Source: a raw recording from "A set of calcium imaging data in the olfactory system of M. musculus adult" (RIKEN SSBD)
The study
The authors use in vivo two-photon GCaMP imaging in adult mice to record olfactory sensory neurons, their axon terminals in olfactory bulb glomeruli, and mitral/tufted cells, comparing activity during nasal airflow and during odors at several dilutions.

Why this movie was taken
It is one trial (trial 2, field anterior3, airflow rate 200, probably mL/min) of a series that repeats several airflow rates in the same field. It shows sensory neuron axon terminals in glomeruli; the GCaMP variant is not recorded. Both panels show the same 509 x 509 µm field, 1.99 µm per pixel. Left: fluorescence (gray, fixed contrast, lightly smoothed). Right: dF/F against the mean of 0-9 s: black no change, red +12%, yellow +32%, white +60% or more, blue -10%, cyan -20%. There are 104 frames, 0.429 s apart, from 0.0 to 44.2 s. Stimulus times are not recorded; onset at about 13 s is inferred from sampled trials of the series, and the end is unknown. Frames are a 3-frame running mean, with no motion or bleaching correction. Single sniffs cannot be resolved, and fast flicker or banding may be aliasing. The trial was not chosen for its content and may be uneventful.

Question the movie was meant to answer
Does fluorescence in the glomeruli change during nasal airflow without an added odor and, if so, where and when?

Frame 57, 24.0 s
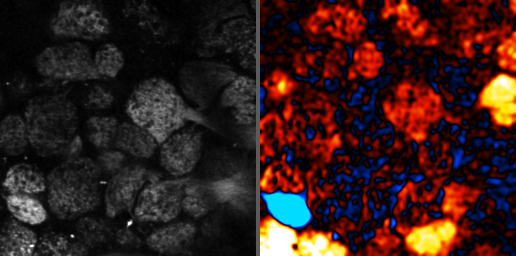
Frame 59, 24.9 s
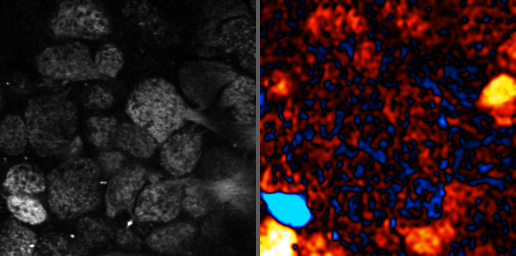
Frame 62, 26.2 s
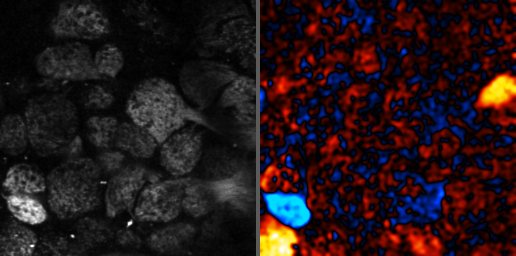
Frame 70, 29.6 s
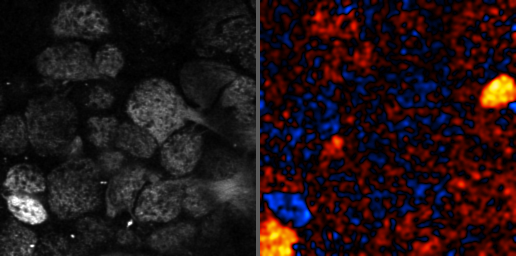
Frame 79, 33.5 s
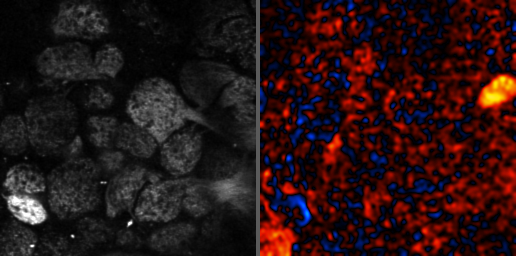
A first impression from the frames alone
The upper lobe keeps a 20-30% plateau for about 20 s after airflow probably ends, while the attached lower lobe clears. Seen: the two lobes rise as one block and keep climbing to over 40% while other channels decline. At 24.9 s a sharp diagonal border separates an upper lobe at 30-35% from a lower lobe at about 12%. The upper lobe stays at about 25-30% to 40 s and is near 20% at the end. The summary reports the same split in other trials. Inference: the decay is far slower than in other terminals, so axons probably keep firing, for example through a retained ligand or a persistent transduction state. A receptor channel that outlasts its stimulus would carry memory of the airflow into the next trial, so baseline normalisation could hide part of its response.

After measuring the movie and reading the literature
One glomerulus stays lit after airflow responses end
In one mouse's smell centre, one cluster of sensory nerve endings stayed bright for about 20 seconds after the response to airflow seemed to end, while the cluster touching it went dark within about two seconds, in all six trials measured, for reasons the movies cannot show.

What could not be tested comes first: no zero-flow or scrubbed-air trial, stimulus record, z-stack or second animal was available. The cause of what follows is open.

Two lobes at the right edge of this field brighten together at about 14 s and by similar amounts. When the field-wide response collapses at about 24 s, the lower lobe is back at rest within about two seconds; the upper stays bright to the end of the recording. This holds in 6 of 6 trials at flows of 50, 200 and 300, all from one field in apparently one mouse. In the main movie the upper lobe is 45% above baseline at 30-40 s and the lower 1.6%. Averaged over the five stronger trials, the upper takes 16 s to fall to 1/e, against 1.1-1.5 s in ordinary glomeruli.

It is not made by the processing. A 1.3 s running mean cannot make a 16 s tail, registration leaves it, texture is unchanged, nothing saturates, and the border is about 8 um wide across tissue that responded evenly. Unknown detector offset makes the percentages uncertain, not the split.

The likeliest anatomy is two glomeruli, or two receptor domains, pressed together. Mixed domains, defined by odor tuning, occur in about 5% of glomeruli in animals that keep OMP (PMC6265328). What is left as new is a split by decay after airflow.

Why the upper lobe is slow is undecided. One trial, rate 50, speaks for continuing drive: the signal falls to 8% at 20 s, then rises to 26% at 28 s, and a passive kernel fitted to the other trials predicts only 11%. But about half of this rise is field-wide. Corrected with reference glomeruli it is 14% to 23%, and the raw rise (0.177) barely exceeds the largest of 87 other patches (0.169). The same passive kernel explains 89-95% of the variance in the five stronger trials, and a rebound there is not significant. I therefore put continuing drive at about 50% and slow clearance at about 40%. Lingering trace odorant would be the likeliest drive, untested.

Memory across trials is not supported: the lobe starts each of six trials at 0.078-0.085, below the 0.094-0.108 at trial ends.

The record has no paper text and the probable source could not be read, so the authors may have plotted this. Other opened papers report persistent calcium in an Olfr73 neuron's cilia and post-odor activity in output neurons. This is a solid, repeatable observation in one structure, with modest novelty.

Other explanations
1) Focus change or motion. For: about 0.25 px residual shift in several trials. Against: survives registration, texture unchanged, neighbour shows nothing, present at rate 50 with 0.05 px. About 3%.
2) Slow calcium clearance or buffering in these axons. For: a fast plus slow passive kernel explains 89-95% of variance in five trials. Against: similar rise in both lobes; underpredicts the rate-50 trial; that kernel's tau of 47 s also underpredicts 30-33 s in four of those five trials (by 0.06-0.13) and overpredicts the end in four of five. About 40%.
3) Retained trace odorant acting on one receptor type. For: selective and slow. Against: no direct evidence; needs scrubbed air. About 30%.
4) Receptor or transduction state outlasting pure airflow. No test possible. About 10-12%.
5) Remaining low airflow or resumed breathing after 24 s. No stimulus or breathing trace. About 10%; a flat baseline argues against breathing alone.
6) One glomerulus with two domains instead of two glomeruli: not separable here, and compatible with 2-5. The structure is cut by the frame edge.

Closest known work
Nearest opened: PMC6265328: contiguous functional domains inside one glomerular outline in mice, about 4.8% of glomeruli in OMP+/- and OMP+/+ animals, 24.7% in OMP-/-. Same: a sharp functional border in one apparent outline. Differs: domains separated by odor tuning, not by decay. Left as new: a split visible only after an airflow response, by decay rate, in one structure.
PMC8085013 (opened): calcium activity persisted in cilia of a rat Olfr73 neuron after a short 1 mM eugenol pulse. Same: sensory-neuron calcium outlasting stimulus. Differs: cilia, isolated, odorant.
PMC13066794 (opened): long odor-specific post-odor activity in mouse mitral/tufted cells and locust; says sensory neuron activity 'largely ceases after odor offset'. Differs: output neurons.
PMC6768483 (opened): flow and pressure changes give mild suppression in dorsal and responses in lateral bulb glomeruli; passages read show no long tails.
PMC9352350, PMC8369031, PMC4585128, PMC7335155 (opened): keyword passages only; no such tail reported.

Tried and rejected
- Delayed rise at rate 50 as strong proof of continuing drive: weakened, since about half is field-wide and 1 of 1 trial only.
- Rebound at 29.5-32 s: 6 of 6 by trough-to-peak picking (biased), not significant in fixed windows (p=0.12); dropped. Minus the central glomerulus it was +0.009, 0.023, 0.015, 0.100, -0.029, -0.050.
- Carry-over: resting F resets; trial order and spacing unknown. Upper responses shrink over 200_2, 200_3, 200_4 (0.79, 0.64, 0.55), but so do the lower lobe's (0.76, 0.70, 0.60).
- 'Keeps climbing while others decline': not at rate 50.
- Uniqueness: bottom-left glomerulus also decays slowly but clears by about 42 s in all six; the x75,y143 structure has a weak late rise (p<0.001 uncorrected), partly shared with field-wide recovery.
- A first run of the kernel test returned nothing and was repeated. One search was refused at the limit.
- Processing: a 3-frame running mean (1.3 s) and about 4 um blur cannot make a 16 s tail or a lobe-specific one; the 8-bit, gamma-encoded gray panel and unknown offset affect size, not the split. All frames were used; no projection.

